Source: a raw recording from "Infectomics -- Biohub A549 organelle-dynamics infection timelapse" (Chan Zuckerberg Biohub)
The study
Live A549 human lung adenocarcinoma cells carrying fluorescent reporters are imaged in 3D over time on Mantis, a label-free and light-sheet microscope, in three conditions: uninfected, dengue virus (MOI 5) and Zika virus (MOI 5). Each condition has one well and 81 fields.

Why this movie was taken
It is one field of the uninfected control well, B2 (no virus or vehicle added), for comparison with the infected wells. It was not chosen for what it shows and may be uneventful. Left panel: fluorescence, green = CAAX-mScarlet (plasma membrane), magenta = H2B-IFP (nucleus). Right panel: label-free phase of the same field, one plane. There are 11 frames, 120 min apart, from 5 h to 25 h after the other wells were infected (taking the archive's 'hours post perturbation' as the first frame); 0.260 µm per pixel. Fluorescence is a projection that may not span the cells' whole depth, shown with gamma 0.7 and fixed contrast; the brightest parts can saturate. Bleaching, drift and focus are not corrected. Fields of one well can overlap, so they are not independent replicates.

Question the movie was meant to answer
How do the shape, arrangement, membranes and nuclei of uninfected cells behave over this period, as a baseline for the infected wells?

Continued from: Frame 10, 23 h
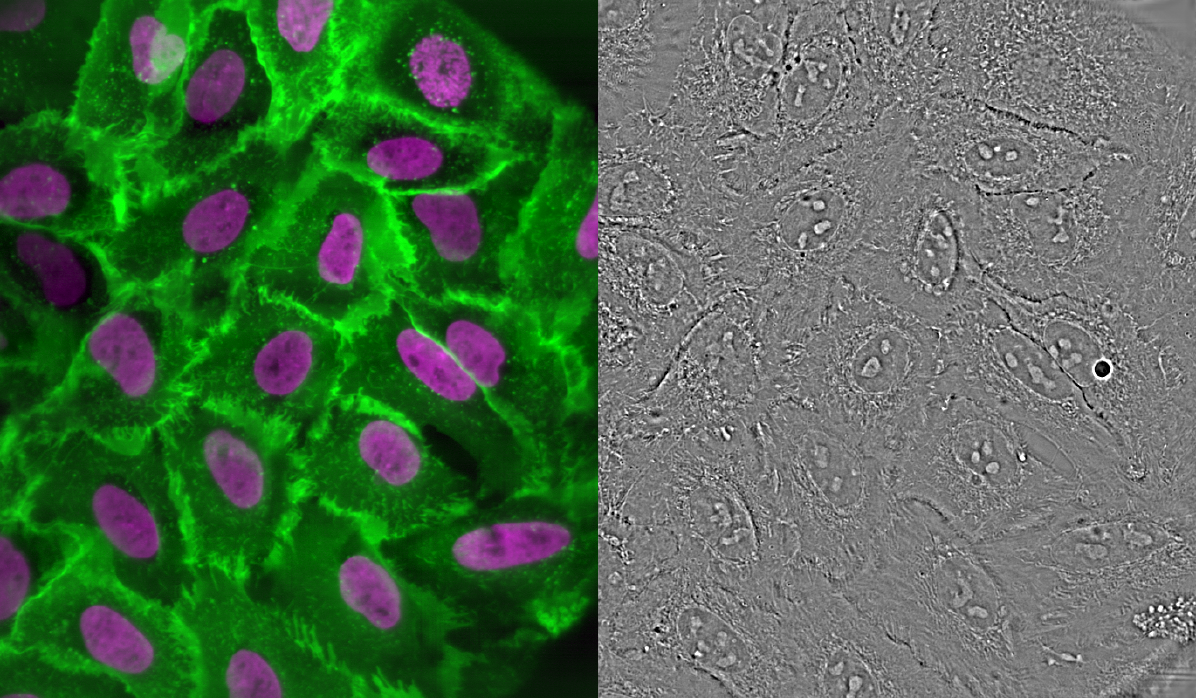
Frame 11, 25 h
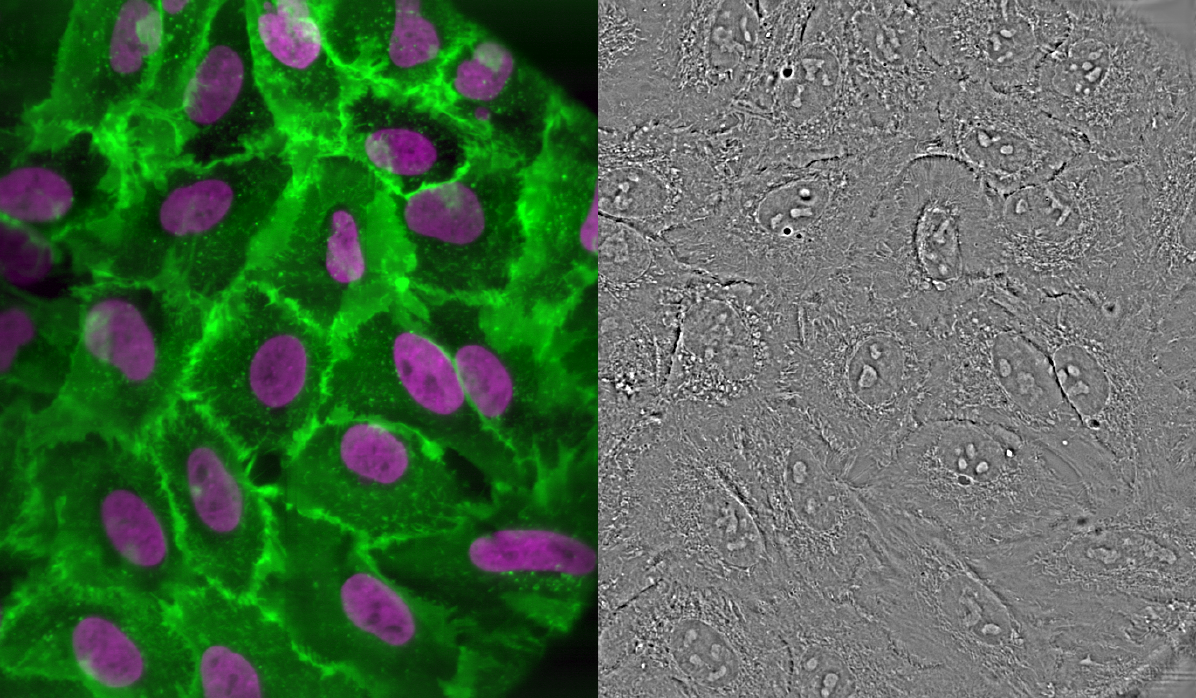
The prophase cell has completed mitosis. Where its mottled nucleus lay, two smaller nuclei now sit apart in spread cells, with smooth H2B and nucleoli visible again in phase. Chromosome segregation, nuclear re-formation and much of respreading therefore fitted within two hours, even in a nearly closed sheet. A small H2B-positive body beside the right-hand nucleus could be a micronucleus from a lagging chromosome, though a nuclear bleb or fragment is possible.

Elsewhere, neighbours continue to slide over or under one another. CAAX-bright patches now overlie parts of several nuclei, probably overlapping lamellae. The central cell has a broad fan with a sharp arched edge, while its nucleus has narrowed and pinched at one end, probably under cytoskeletal tension. The gap below the side-by-side pair has shrunk to roughly half but is still visible, and another small one has opened elsewhere.

The granular body at the margin has gone, favouring loose debris or a detached cell. Baseline behaviour here is thus repeated division, crawling and reversible nuclear deformation, without a confirmed death.

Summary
These A549 cells form a sheet by spreading and crawling over bare substrate, adhering to neighbours and dividing. At 5 h the sheet had large gaps and its cells were mostly flat and in interphase. Daughter pairs were seen at 7 and 9 h, and probably again at 11 and 13 h. They respread within about one frame interval, helping to fill the gaps. A cell with four-armed chromosomes at 13 h had left mitosis by 15 h, with a probable micronucleus beside one of the nuclei then in its place. A metaphase-like plate at 17 h had become two flat daughters by 19 h, when the sheet was nearly continuous. The cells then mainly rearranged, shifting their CAAX-rich overlaps and reversibly deforming their nuclei. Small gaps reopened at 23 and 25 h. Division continued, with probable prophase at 23 h giving two interphase nuclei by 25 h. Neither reporter showed a confirmed death, and the compact granular cell of 5 h spread instead of dying.

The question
The movie answers partly. Uninfected cells go from a gapped to a nearly closed sheet: bare substrate stayed near 12% of the lit field from 5 to 9 h, fell to about 6% at 11 h and was under 1% by 17 h. Neighbours keep changing places afterwards (21 to 25 h). Their membranes stay ruffled and CAAX-rich at contacts, with retraction fibres around dividing cells (7 and 17 h). Most nuclei remain oval with distinct nucleoli, but lobed, creased or pinched nuclei (5, 19 and 25 h) and probable micronuclei (11, 15 and 25 h) also occur. Such features alone therefore cannot signal infection. Sampling every two hours leaves identities, division counts and mitotic duration uncertain. One field crossed by moving cells gives no reliable rates, and no infected cells are shown for comparison.

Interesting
1. Four-armed chromosomes at 13 h, followed by three nearby nuclei at 15 h, could mean a multipolar division. The arrangement is clear but the outcome is uncertain: that side of the sheet gained only one nucleus, so two daughters plus an incoming neighbour fit better than three daughters. The small H2B body beside one nucleus from 15 h would fit a lagging chromosome, as proposed for cancer cells whose multipolar prometaphases become bipolar before anaphase (PMC2719800). Imaging every 2–3 minutes with tubulin and centrosome markers would distinguish these, and would show whether the body forms from a laggard.

2. The metaphase cell at 17 h kept long retraction fibres, and its daughters occupied the ground along its long axis by 19 h. Retained adhesions may orient the spindle and guide respreading, as retraction fibres do in other cultured cells (PMC7614879). I am fairly sure of the sequence, but not the cause. Micropatterned substrates, or integrin-β1 perturbation with talin imaging, could test this.

3. The granular cell at 5 h kept an intact nucleus and spread by 17 h, suggesting recoverable stress or late attachment. Recovery is likely, its origin unknown. Lipid-droplet and lysosome dyes with a caspase reporter could identify the granules and test for stress.

